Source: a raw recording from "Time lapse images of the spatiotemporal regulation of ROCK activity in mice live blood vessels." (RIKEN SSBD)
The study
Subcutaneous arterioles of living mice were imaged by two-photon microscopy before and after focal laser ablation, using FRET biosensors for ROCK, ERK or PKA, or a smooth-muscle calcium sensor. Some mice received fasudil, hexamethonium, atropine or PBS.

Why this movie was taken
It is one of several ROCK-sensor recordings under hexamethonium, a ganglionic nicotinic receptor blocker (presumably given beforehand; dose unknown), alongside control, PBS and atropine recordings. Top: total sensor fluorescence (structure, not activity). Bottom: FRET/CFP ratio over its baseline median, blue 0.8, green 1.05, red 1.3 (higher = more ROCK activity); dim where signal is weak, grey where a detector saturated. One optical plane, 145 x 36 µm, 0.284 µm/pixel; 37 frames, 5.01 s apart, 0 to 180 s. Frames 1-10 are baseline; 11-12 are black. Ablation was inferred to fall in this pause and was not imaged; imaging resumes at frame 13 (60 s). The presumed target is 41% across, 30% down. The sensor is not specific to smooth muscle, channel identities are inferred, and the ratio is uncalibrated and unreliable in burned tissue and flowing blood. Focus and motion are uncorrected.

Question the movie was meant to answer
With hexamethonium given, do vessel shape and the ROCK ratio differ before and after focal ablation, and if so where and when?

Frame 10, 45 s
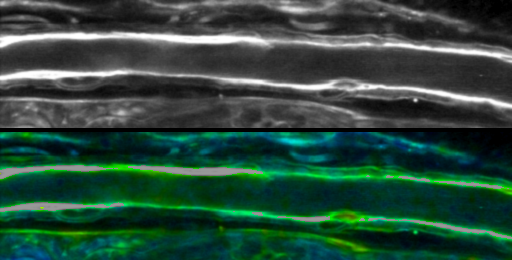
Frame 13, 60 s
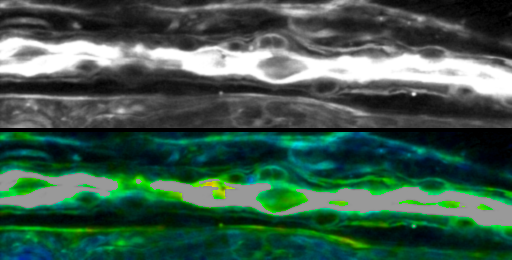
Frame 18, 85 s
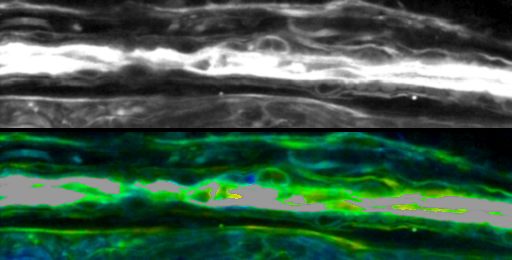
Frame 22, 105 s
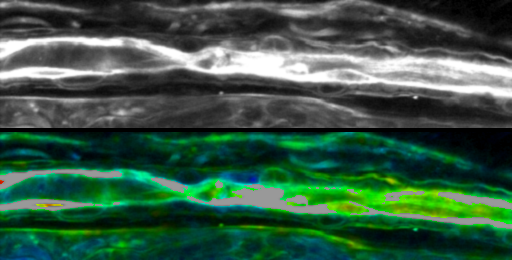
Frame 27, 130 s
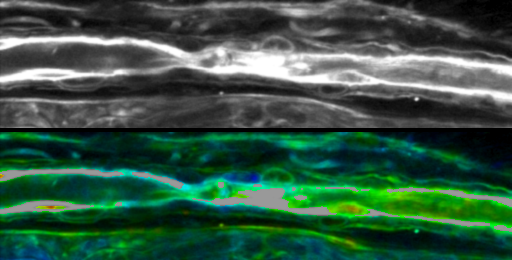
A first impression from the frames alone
The two sides of one wound reopen by different routes: one abruptly, one gradually. Seen: one side is tightest near 90 s, then opens within about 15-20 s into a lens-shaped lumen that tapers shut at the neck. The other side starts loosening near 80 s and widens slowly to the end of the movie. Inference: the fast opening looks like a snap-through, as if arterial pressure behind a closed plug passed a threshold that the relaxing muscle could no longer resist. The slow side would then be downstream and poorly pressurised, so its opening would follow muscle relaxation alone. Unequal muscle recovery is the main alternative.

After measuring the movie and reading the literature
Two sides of a wounded arteriole reopen differently
After a laser wound clamped a small artery shut, its left side widened mostly within about 10-15 seconds while its right side widened slowly over more than a minute, and the left side also opened first in three of the five other vessels examined; whether the left is the side nearer the heart is likely but untested.

A laser wound made this arteriole clamp nearly shut. The left side then opened quickly and the right side crept open. The contrast is real; its cause was not tested.

On the left, outer width stayed near 8 um from 60 to 95 s, reached 10.8 um by 105 s and then almost levelled off; the lumen made a third of its recovery in one 5 s step, at three thresholds. On the right, outer width rose almost steadily from 5 to 12 um over some 110 s (kymographs). Nearby tissue did not jump at the step. A single plane through a hazy right lumen could still exaggerate the difference, and the left started less closed.

The left opened first in three of five other vessels: one under atropine, one control and one under hexamethonium. So four of six follow this order; one shows no order and one opened everywhere within a frame. The sharpest openings, 1.2 to 9.0 um and 1.1 to 7.0 um in one frame, are in the atropine and control movies, so the step does not need hexamethonium. The right was not always gradual: under atropine it opened late but then quickly.

Is left upstream? Streaks suggest rightward flow if lines are scanned downward, and clot debris lies to the right of the wound in three movies. Yet one of the vessels with the clearest such signs is the one that shows no order, and fitted slopes in another were mostly slightly negative. No vessel with reversed flow was available, so a fixed left-right difference is not excluded.

Two explanations remain close. Pressure behind a closed neck could distend the upstream segment once tone falls below a threshold, an established principle. Or the muscle may simply recover unequally: in the main movie the slow side's ROCK ratio rose and decayed while the fast side's did not, and small falls in ratio accompany the fast opening here and in two other movies. Against muscle alone, the first side to open in one hexamethonium vessel had the higher ratio while closed. The ratio is uncalibrated and up to 84% of wall pixels are saturated. I put pressure at about 45% and muscle alone at about 35%.

The source paper was not found. What may be new is only the order of reopening around one wound. Flow line scans, calcium on both sides and vessels mounted in both directions would decide it.

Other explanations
1. Unequal muscle recovery alone (about 35%). For: in main the slow side's hue falls from about 0.40 at baseline to 0.27 at f18-f20 (higher ratio) and recovers to 0.35, while the fast side shows no rise; small ratio falls accompany opening in main, 7f and control. Against: in 7f the left had the higher ratio during closure (hue 0.33 against 0.38-0.39) yet opened first. The ratio omits saturated wall pixels (19-84% across regions and frames), is uncalibrated and may change with lumen haze, so it cannot decide.
2. Optical plane and geometry (about 15%). For: the right lumen in main is hazy and striped at f22-f28, as if the plane grazed the wall; in atropine the right wall changes plane at f22-f23, so its late opening is less secure. Left-right order is also the same in all four positive movies, so a fixed left-right difference cannot be excluded without a reversed vessel. Against: outer width in main, less dependent on haze, also ramps slowly, and the background is stable.
3. Loosening of a plug or inflow from outside the field (about 5%): not separable; the vessel beyond the field is unseen.

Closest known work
Nearest, opened (passages): PMC12941644, review of critical closing pressure. Same: a constricted arteriole snaps shut below a threshold pressure and reopens only above it; instability credited to Burton 1951. Differs: whole-bed and clinical argument; nothing on the two sides of one wound in the passages read. What is left as new is only the left-right order of reopening around one wound, in 4 of 6 vessels.
PMC9481242, opened (passages): optogenetic constriction of brain arterioles. Same: imposed constriction with downstream flow reduced or briefly stopped. Differs: modest constriction, no wound, no two-sided reopening in the passages read.
PMC4188025, not opened (abstract opening): smooth-muscle calcium in arterioles of biosensor mice; no wound mentioned.
PMC11406265, not opened (abstract opening): laser injury of capillaries followed by constriction of upstream vessels; different vessel and timescale.

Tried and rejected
Fixed-threshold width was contaminated on the left of the main movie by neighbouring structures (14.6-18.9 um throughout); replaced by a measure bounded by the baseline walls. Checks stopped with errors; a check completed the movies, for lumen only. A check widths become unreliable late in 4c and 7f, where the vessel outgrows its baseline bounds; only the first opening is used. Automatic streak slopes failed in many frames and in 7f were mostly slightly negative; high-passed pictures were read by eye instead, so direction stays an inference. My first report said the left ratio did not change at opening; rereading a check shows a small fall, now listed as evidence against. Searches ran out before one on direct observation of sudden opening could run.

